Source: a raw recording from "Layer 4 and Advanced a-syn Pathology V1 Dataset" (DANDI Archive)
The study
Alpha-synuclein preformed fibrils, which seed Lewy-like aggregates, were injected into mouse primary visual cortex (V1), and neuronal calcium was later imaged there. One arm images layer 4 at 3-6 months; this file belongs to the advanced-stage arm (Thy1-jRGECO1a mice, 11-13 months).

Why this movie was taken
It is one of many runs collected to follow V1 activity, not chosen for its content, and may be uneventful. Live mouse 1232, 11 months after injection; whether it received fibrils or was a control is not stated. The run is labelled DG, read as drifting gratings; stimulus times are not stored. Two-photon imaging of jRGECO1a, a red calcium indicator in excitatory neurons, brighter when they fire; it does not label aggregates. Left: fluorescence, fixed contrast. Right: the same field as dF/F above each pixel's 30th percentile in this clip, black 0% to white +50%; fine speckle is noise, embossed edges are tissue motion. 150 frames, 0.4 s apart (four 10 Hz raw frames averaged), cover 0-59.6 s, an excerpt (raw frames 707-1306 of 1500). Frames were rigidly aligned (largest shift 1 px) and smoothed in time and space, so brief or faint events may be blurred. Bleaching uncorrected; scale and depth not given; the picture may be rotated or mirrored.

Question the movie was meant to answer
Do neurons in this field change in calcium signal during the run, and if so which, when and how strongly?

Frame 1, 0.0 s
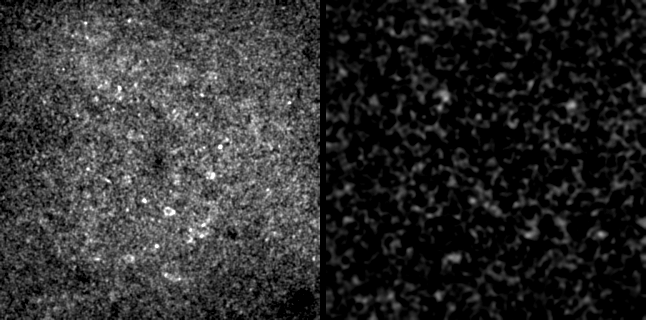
This is a patch of primary visual cortex in a live mouse, where Thy1-driven jRGECO1a reports calcium in excitatory neurons. When such a neuron fires, voltage-gated channels admit calcium, the sensor binds it and brightens, and the signal decays over hundreds of milliseconds as calcium is pumped out and unbinds. In healthy V1, drifting gratings excite sparse sets of orientation-tuned cells. The study asks how this activity fares long after fibrils seed alpha-synuclein aggregation, but this animal's treatment is not stated, so nothing here can be assigned to pathology.

The network looks quiet at the outset. A few neurons stand out as small rings, as expected when indicator fills the cytoplasm but not the nucleus, amid a haze probably made of neuropil and out-of-focus cells. The tiny bright puncta could be processes or sensor accumulated in lysosomes, as reported in V1 neurons expressing jRGECO1a [PMC4846379, PMC6181368], so brightness alone does not mean firing. Dark gaps are probably blood vessels.

In dF/F, a few compact patches, including two in the upper half of the field, rise modestly above the speckle, peaking near 30-35%. They could be weakly active cells or the decay of earlier transients; only persistence or recurrence would separate them from noise. No population-wide response is present.

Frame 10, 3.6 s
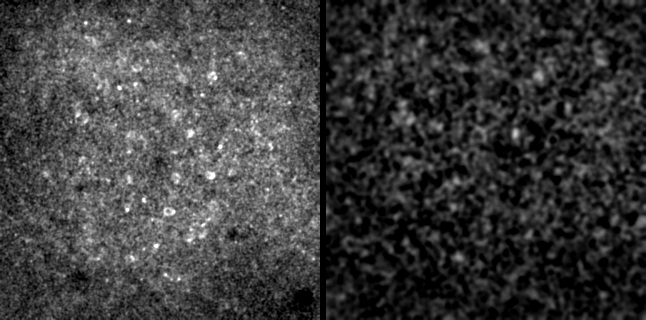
Individual excitatory neurons are now firing in brief, staggered episodes, a sparse pattern rather than one population volley. The conspicuous ring-shaped neuron below the centre brightens by 0.8 s, with dF/F around 30%, stays raised at 1.2 s, is fading at 1.6 s and is near background by 2.0 s. That time course fits a short burst followed by calcium clearance and unbinding from jRGECO1a.

Other cells then take over. At 2.0 s two small cells, at the top and left edges of the field, reach 45-50%, the strongest rises so far. By 3.2 s a ring-shaped soma in the upper part of the field reaches perhaps 40-45% and is already fading at 3.6 s, while a smaller cell well below it is still brightening toward 40%. Gains in raw fluorescence accompany these last two, which argues for real calcium entry over speckle. Different tuning or spontaneous firing could explain the order; without stimulus times, neither can be chosen.

One early upper patch faded over about a second, supporting a decaying transient. At 3.6 s the background is raised across the field, most in the upper part, possibly neuropil input. A weaker lift came and went at 0.8-1.6 s, so the diffuse signal is already fluctuating, though its cause is unknown.

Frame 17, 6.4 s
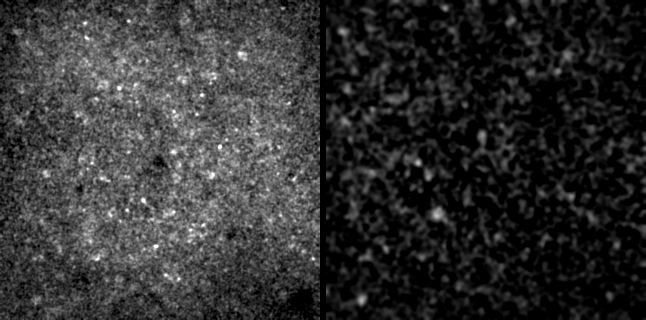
One excitatory neuron low in the field and another to the left of the ring-shaped neuron fire in turn. The low cell strengthens through 4.4-4.8 s, to about 40%, and is gone by 5.6 s. The left cell is bright at 5.6 s, reaches the 50% display limit at 6.0 s and is fading by 6.4 s. Both rises last about a second, as expected for short bursts and calcium clearance.

Meanwhile the ring-shaped neuron and the bright soma to its upper right lose fluorescence, each dropping by roughly 15% between 3.6 and 6.4 s, while other somata, including one at upper right, become clearer. A fall in calcium from a raised level could dim the first two. Brain movement in depth is also possible, because the bright soma thins to a crescent. Yet most small vessels and the brightest puncta keep their contrast, so any shift is small and does not replace one set of cells with another. Raw brightness in a single cell still cannot separate the two explanations.

The background dF/F, raised at 4.0 s, rises again at 5.6 s and falls by 6.4 s, which could be waxing and waning neuropil input; it brings no volley of somata.

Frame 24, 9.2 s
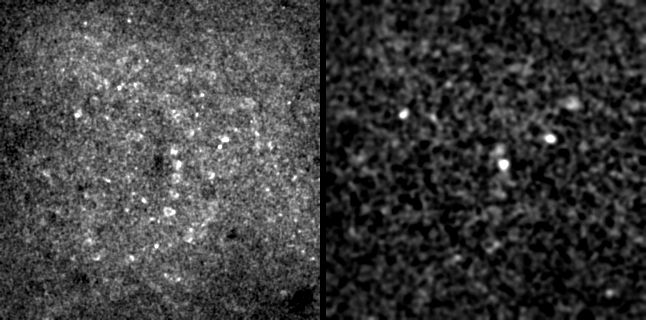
Several excitatory neurons now fire strongly within about a second, the clearest cluster of activity so far. After a quiet 6.8 s, one small upper-left cell reaches about 40% at 7.2 s and a cell low in the field follows. Two small cells in the upper left part of the field then rise to 45-50% or more by 8.0-8.4 s and are fading at 9.2 s. By 8.8 s a cell just right of the central dark gap and another farther to its upper right appear together, both still at or above the 50% display limit at 9.2 s, when a third at upper left joins. A neighbour directly above the gap cell rises more weakly, to about 40%. Shared drive, perhaps a grating, or spontaneous activity could explain this near-coincidence.

The ring-shaped neuron is clear again in fluorescence. A small movement in depth could contribute to that and to weaker patches beside the gap cell, but the compact, staggered strong rises look more like calcium entry. The background lifts at 8.8-9.2 s, as it did near 1.2, 4.0 and 5.6 s, possibly neuropil input, though most neurons remain quiet.

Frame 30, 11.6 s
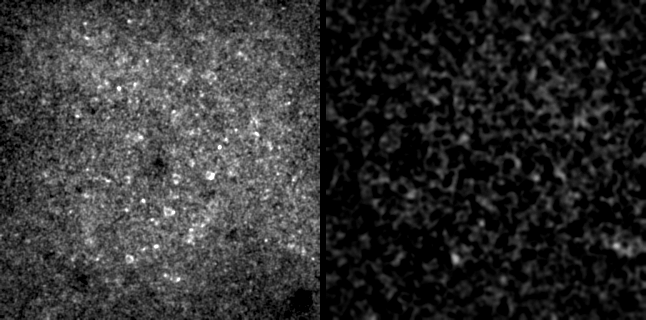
The active cluster dissolves over about two seconds, each neuron on its own schedule, and most of the field ends near baseline. The cell at far upper right of centre is already fading at 9.6 s. The one beside the central gap stays at the display limit to 10.0 s and is gone by 10.8 s, while the neighbour above it peaks more weakly, near 45%, at 9.6 s. The upper-left cell persists to 10.8 s before fading. The longer signals probably reflect repeated firing, since half-decay times in Thy1-jRGECO1a mice averaged only 0.11-0.18 s [PMC6181368].

New cells also join: the ring-shaped neuron rises to roughly 40-45% at 10.0 s and settles by 10.8 s, its second episode, and a soma just upper left of the gap reaches the limit at 10.8 s. A cell near the lower right edge follows, reaching the limit at 11.2 s and still near 35-40% at 11.6 s. These staggered rises and decays are hard to explain by one common focus shift.

The bright soma upper right of the ring neuron, dim at 9.6-10.0 s, regains fluorescence by 10.8-11.2 s with only about 20% dF/F, so either a small depth movement or a modest calcium rise could explain it. The background falls too, through waning neuropil activity or movement.

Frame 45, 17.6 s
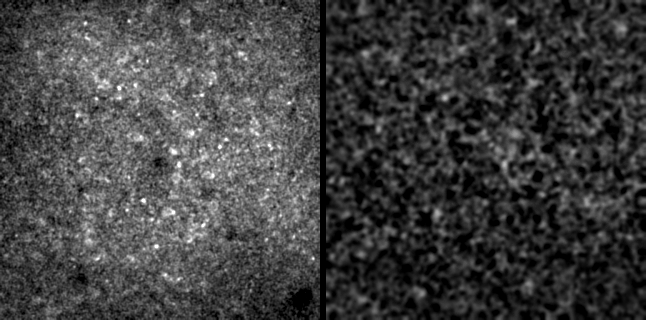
Firing continues in isolated neurons, then somata go quiet. At 12.0-12.4 s a soma low in the field, which brightened at 4.8 s too, and a small cell in the right half both reach the display limit. A compact soma to the upper right of the central dark gap follows at about 50% at 12.8 s, and an upper-field cell nears 40-45% at 13.2 s; most have faded by 13.6 s. Another soma, low and left, reaches the limit at 14.8 s, is still near 45% at 15.2 s and is silent by 15.6 s. The brevity and compactness of these rises fit short bursts better than a focus change.

By 17.2-17.6 s a diffuse lift spans the whole field, without strong somatic peaks. It follows similar, weaker lifts near 9.2 and 13.2 s, so the diffuse signal is rising about every 4 s. That spacing suggests a periodic drive, perhaps gratings reaching neuropil, although no stimulus times are available and arousal or movement could also contribute. The bright soma beside the ring neuron thins and leaves a dark hole in dF/F as somata beside the gap become clearer, so a small depth shift or a fall in that cell's calcium accompanies the lift.

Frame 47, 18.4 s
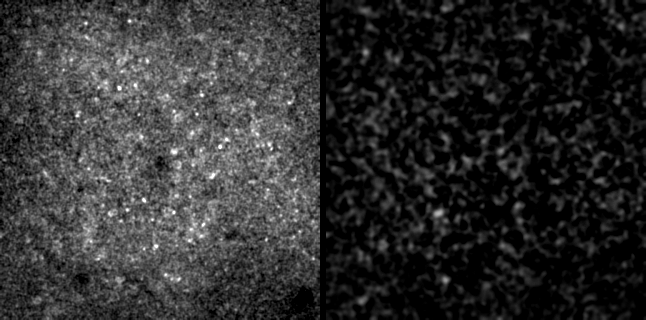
The broad lift collapses within 0.8 s, from about 8% to 3% mean dF/F, on both sides of the field. Such a rapid, field-wide fall fits diffuse neuropil calcium subsiding at the end of a periodic input, though movement may add to it. The ring-shaped neuron, still visible at 17.6 s, loses a further tenth or so of its fluorescence by 18.4 s, and the somata just right of the central gap dim too. The dark gap near the lower right corner, probably a vessel, and the bright puncta keep their contrast, so there is no strong defocus, although a small shift could still change how somata are cut.

One small cell well to the left of the ring neuron rises to about 40% at 18.0 s and remains raised at 18.4 s, while becoming clearer in fluorescence. It is the cell that brightened at 5.6-6.0 s, again as the ring neuron and its bright neighbour dimmed. That repeated pairing could mean entry into focus, or two groups of neurons active at opposite times. No other strong somatic response emerges.

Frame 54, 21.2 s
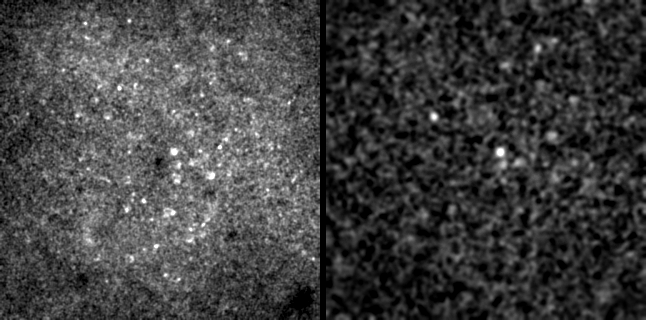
Excitatory neurons fire again in a staggered sequence, ending in a second cluster beside the central gap. At 18.8 s two small cells low in the field rise, and by 19.2 s the right one nears 50%, alongside another at the far left edge. By 20.0 s an upper-left cell reaches the display limit, then fades as a neighbour to its right reaches the limit at 20.8-21.2 s. Beside the gap, a cell at its upper right climbs to the limit by 21.2 s. This is the neighbour that rose only weakly at 9.2-10.0 s; the cell just below it, which led that earlier cluster, now reaches only 35-40%. So two adjacent neurons exchange the leading role, as cells with different preferences might under changing stimuli, although a grating cannot be credited without stimulus times.

The ring neuron and its bright neighbour regain fluorescence by 19.2 s with little dF/F, as the small cell far to the left fades; a small depth movement or opposite activity remains possible. The background lifts again by 21.2 s to about 8%, some 4 s after the 17.6 s lift, strengthening the case for a periodic, probably neuropil, signal.

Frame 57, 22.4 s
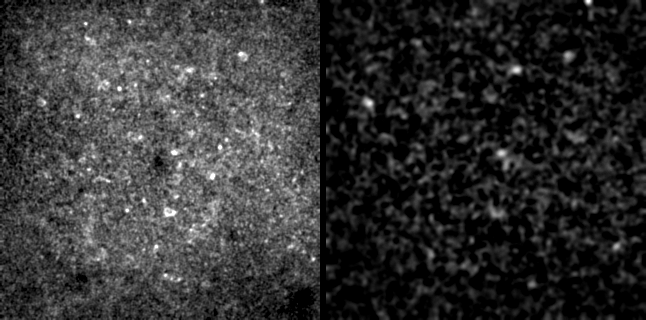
The second cluster hands over to other excitatory neurons. The cell at the gap's upper right holds at the display limit through 22.0 s, then drops to roughly 40% by 22.4 s, while the cell just below it peaks near 40% and fades with it. Repeated firing followed by calcium clearance would fit the longer signal. The upper-left partner is already silent at 21.6 s, so the cells do not share one decay.

The ring-shaped neuron joins at 21.6-22.4 s, reaching about 35%, its clearest rise since 14.8 s. By 22.0-22.4 s, a soma at far left and another above centre reach about 45%, while one at the top edge is at the limit from 21.6 s. The far-left soma was also raised at 10.4 s, just after the ring neuron's episode. An upper-right soma rises more weakly as it becomes distinct in fluorescence, so for that cell a change of focus remains plausible.

The background falls from about 8% to 4% by 22.4 s, as it did within a second of the 17.6 s lift. This again looks like a brief, diffuse response ending, probably in neuropil, without a somatic volley.

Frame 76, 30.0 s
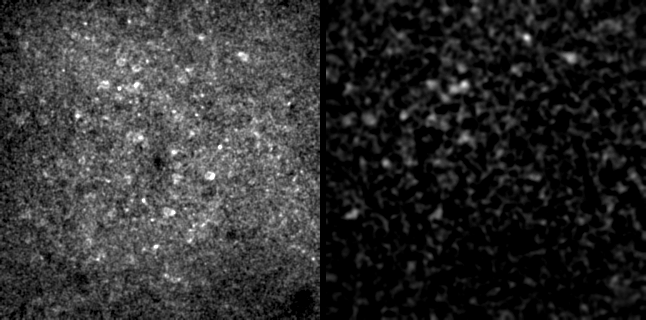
Excitatory neurons keep firing in brief, scattered episodes, then a group of upper-left cells becomes active together. A soma to the upper right of the central gap reaches the display limit at 24.8-25.2 s. A soma low in the field holds the limit at 27.2-27.6 s and is near baseline by 28.8 s. The ring neuron and its bright neighbour stay visible, so a strong burst followed by calcium clearance fits better than refocusing. A compact upper-left cell is at the limit at 28.8-29.2 s and fades by 30.0 s. The upper-right soma, already in view, reaches the limit at 28.8-29.6 s, so firing is now more plausible for it.

A small cell close to the left of the ring neuron, not the more distant one seen at 6.0 and 18.0 s, rises to about 40% at 23.6-24.0 s and again at 28.0 s. The two small cells have so far been active at different times.

Broad lifts peak near 25.2 and 28.4 s, continuing the spacing of about 4 s and favouring periodic input over chance movement.

By 30.0 s several neighbouring upper-left somata rise to perhaps 30-45% and show clearer rings. Shared input could drive them, but refocusing may contribute; the lower field stays quiet.

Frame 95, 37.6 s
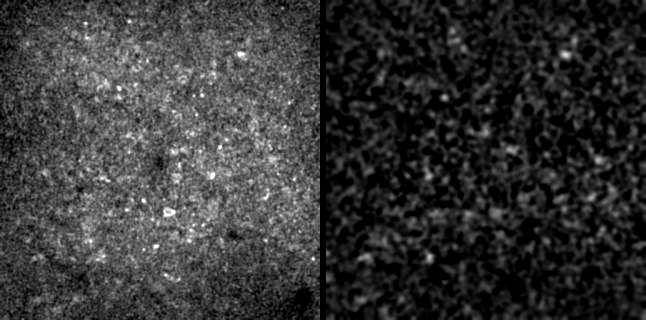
Firing returns to isolated excitatory neurons after the upper-left group falls silent by 31.2 s. One of its members first reaches the display limit at 30.4 s; the somata then lose dF/F together and their rings become less distinct, which shared input ending or refocusing could explain. At 31.6-32.0 s a right-side cell and one near the bottom reach about 45%. By 32.4 s one soma in the upper field, left of centre, reaches the limit and stays there to 32.8 s, then is near baseline by 33.6 s. Two somata near the bottom of the field follow, one at the limit at 34.8 s and the other near 40% at 35.2-35.6 s, with the small cell close to the left of the ring neuron also near 40% at 35.6 s. At 36.4-36.8 s a small cell touching the lower left of the ring neuron reaches the limit and is quiet by 37.2 s. Such compact rises fit short bursts and calcium clearance better than a field-wide focus change.

At 37.6 s the upper-right soma rises to perhaps 45%, but it had nearly vanished at 35.2 s, so depth movement may contribute. Broad, weak lifts at 33.2 and 37.2 s again fall about 4 s apart, consistent with periodic diffuse input.

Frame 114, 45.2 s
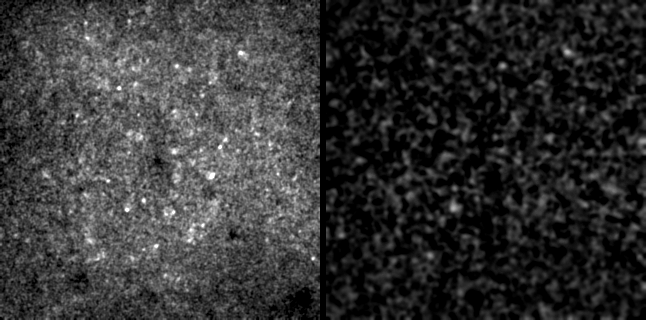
Excitatory neurons take turns firing strongly, without a field-wide volley, and by 45.2 s the network is again nearly quiet. The clearest event belongs to the ring-shaped neuron: from 41.6 to 42.4 s it is at the display limit and its ring looks filled in, then at 42.8 s it is near baseline with the ring still distinct. Staying in focus, it most likely fired a burst and cleared its calcium, its strongest episode so far. The far-left soma rises with it to 45-50% at 42.0 s, as it did near 10.4 and 22.0-22.4 s, while the cell at the gap's upper right rises more weakly, to about 35%. At 42.8 s a soma upper left of the gap nears 45-50% and one near the lower right edge is at the limit; both are quiet by 44.0 s.

The upper-right soma is at the limit at 40.0-40.4 s, but its fluorescence had faded at 38.8 s, so depth movement may contribute.

The small cell close to the left of the ring neuron is at the limit at 43.6-44.0 s, about 2 s after the ring neuron's burst, while that neuron and its bright neighbour remain visible. Firing is therefore likely. Its earlier rises, at 24.0, 28.0 and 35.6 s, came at intervals close to multiples of 4 s.

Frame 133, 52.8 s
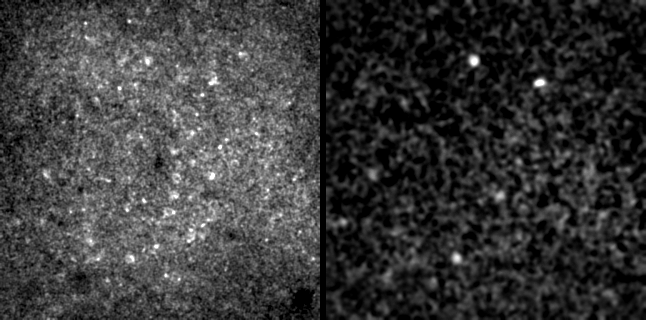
V1's excitatory neurons stay sparse, firing in short turns and then as a staggered group from 51.6 s. A cell at the top edge is at the display limit at 45.6-46.0 s, a soma near the lower right edge is active at 46.4 s, an upper-left cell holds the limit at 47.2-47.6 s and one at the bottom edge nears 50% at 47.6 s. Their brevity fits short bursts and calcium clearance.

The background swings strongly here, from almost nothing at 46.8 s to a lift at 49.6 s and back by 50.8 s, then up again by 52.4 s. During the 49.6-50.0 s lift the more distant small cell left of the ring neuron, last clear at 18.0 s, rises to about 40%.

At 51.6-52.0 s the closer small cell and a soma low in the field both reach the limit, while the ring neuron rises weakly. All three stand out in fluorescence together, which favours firing over focus. By 52.8 s the small cell is quiet and the low soma is still near 45-50%, while two upper-field neurons are at the limit. One lies just below the ring-shaped soma that rose at 3.2 s and again at 51.6 s, perhaps an adjacent cell. Shared periodic drive or chance overlap could produce this handover.

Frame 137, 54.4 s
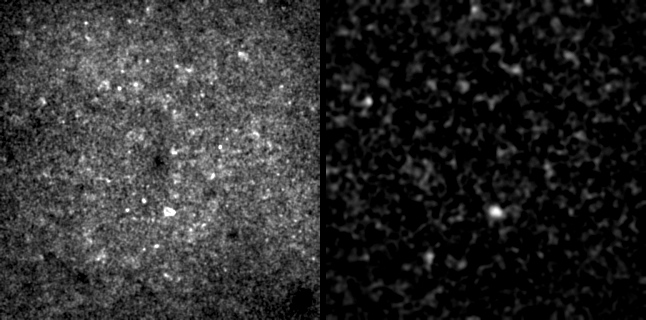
V1's excitatory neurons continue the staggered sequence, with activity ending in one upper pair and appearing in the ring-shaped neuron. The two upper cells stay at the display limit through 53.2 s, then drop to roughly 30% or less by 53.6 s, as expected once firing stops and calcium is cleared. A soma between the central gap and the ring neuron peaks near 45-50% at 53.2 s. The cell at the gap's upper right, the one that led the 21.2 s cluster, follows at the limit at 53.6 s and has faded by 54.4 s; the cell just below it barely rises.

The ring neuron is already distinct at 53.6 s with little compact dF/F, then climbs to the limit by 54.4 s as its ring fills in. Prior visibility and a falling background favour another strong burst over refocusing alone. The far-left soma rises with it at 54.0-54.4 s, the fourth time the two have been raised nearly together, after about 10, 22 and 42 s. That recurrence makes firing likely for it, perhaps through shared tuning or input. Small depth movement may still contribute, since the bright neighbour dims while upper-left rings become clearer. There is no field-wide somatic volley.

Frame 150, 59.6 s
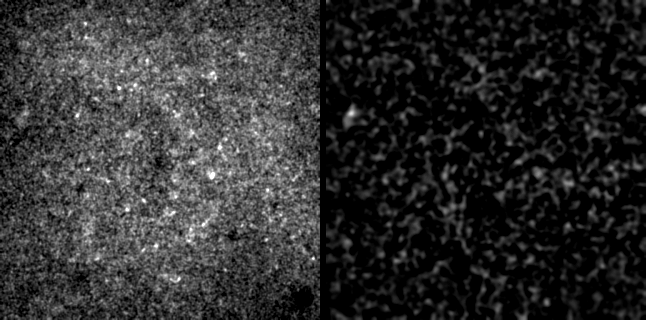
V1's excitatory neurons drop out of the burst sequence and end the clip with scattered, mostly weaker activity. The ring-shaped neuron falls from the display limit to under 20% by 55.2 s, while its ring stays distinct through 56.8 s. This fits the end of firing and calcium clearance, supporting a real burst at 54.4 s. The far-left cell is also silent by 55.2 s.

After a near-silent 56.0 s, single cells take over. The low soma that was at the limit at 51.6-52.4 s rises again to nearly 40% at 56.8 s, one near the lower left reaches about 45% at 57.6-58.0 s, and the bottom soma of the 27.6 s burst reaches about 40% at 58.8-59.2 s. Each rise lasts about a second, consistent with short bursts. A soma near the upper-left corner rises to 30-35% at both 55.2 and 58.8 s, perhaps firing twice. Only a left-edge cell remains clearly raised at 59.6 s.

The ring neuron fades below its earlier clarity as its bright neighbour stays prominent, through falling calcium or small depth movement. Sparse, staggered firing persists to the end without a field-wide somatic volley. The background lifts weakly around 58 s, about 4-5 s after its 53.2 s peak, so the diffuse rhythm weakens here but does not clearly stop.

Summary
Excitatory neurons in this patch of V1 fire sparsely and in turn, on top of a rhythm that repeats every 4.0 s. Spikes open voltage-gated calcium channels, jRGECO1a brightens as it binds the calcium, and clearance and unbinding return it to baseline. Single somata brightened at 0.8-6.4 s. A stronger cluster formed at 8.0-11.2 s, including a cell just right of the central dark gap and then the ring-shaped neuron. A second, at 18.8-22.4 s, was led beside the gap by a different cell, directly above the first. Strong brief events continued, for example at 12.0, 14.8, 24.8, 27.6, 32.4 and 36.4 s, with a strong ring-neuron episode at 41.6-42.4 s. A final sequence ran from 51.6 to 54.4 s, ending in the ring neuron.

Meanwhile the diffuse signal rose and fell by about 5% of mean fluorescence in the average cycle, and many sites peaked in one of two groups about half a cycle apart. Vessels and the brightest puncta mostly kept their contrast, so large depth shifts are unlikely, but the ring neuron's bright neighbour changed shape, so small ones probably occurred.

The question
Largely answered for whether, which, when and how strongly. Many neurons reach or exceed the 50% display limit, usually for about a second, sometimes nearer two. The best examples are the lower gap cell (8.8-10.0 s), the upper gap cell (21.2-22.0 and 53.6 s), the ring neuron (41.6-42.4 and 54.4 s), the low soma (27.2-27.6 s) and the small cell left of the ring neuron (43.6-44.0 and 52.0 s). True peaks are clipped.

The timing is probably stimulus-linked. About 9% of sampled sites show excess fluctuation at exactly 4.0 s, against about 1% at other periods. The same 4.0 s excess appears in all five grating runs compared, including two others from this mouse, but not in the one spontaneous run. The diffuse lift scales roughly with local brightness, which argues against simple stray light from a screen. A 4 s stimulus cycle is therefore the likeliest source, but it is inferred: stimulus times are not stored, preferred orientations cannot be read, and stimulus-linked movement is not fully excluded. No effect of fibrils can be claimed, because treatment is unknown.

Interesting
Two groups of neurons peak about half a cycle apart; the small cell close to the left of the ring neuron, and two low somata, peak opposite the gap cells. They could respond to grating onset and offset, or to opposite phases of a slow drift; a small rhythmic depth movement could mimic part of this. The brightest compact puncta varied by only about 2-5% of their contrast at 4 s, against 16-20% for several somata, which favours calcium. Confidence is moderate. Test by aligning unaveraged traces to stimulus onsets and imaging a calcium-independent label.

The ring neuron and a far-left soma were raised together near 10, 22, 42 and 54 s, more closely than any time-shifted comparison of their traces. They could share tuning or input. Confidence is low to moderate: few events, chosen afterwards. Test over the full run and against grating direction. The two gap cells instead swapped the leading role between clusters, as differently tuned neighbours might.

The ring neuron's bright neighbour stayed prominent with only modest rises, yet dimmed rhythmically, opposite the gap cells. It may express more sensor, hold high resting calcium or move in and out of focus. Confidence is low. Test with depth stacks, lifetime imaging of a suitable sensor, and later histology for alpha-synuclein aggregates.

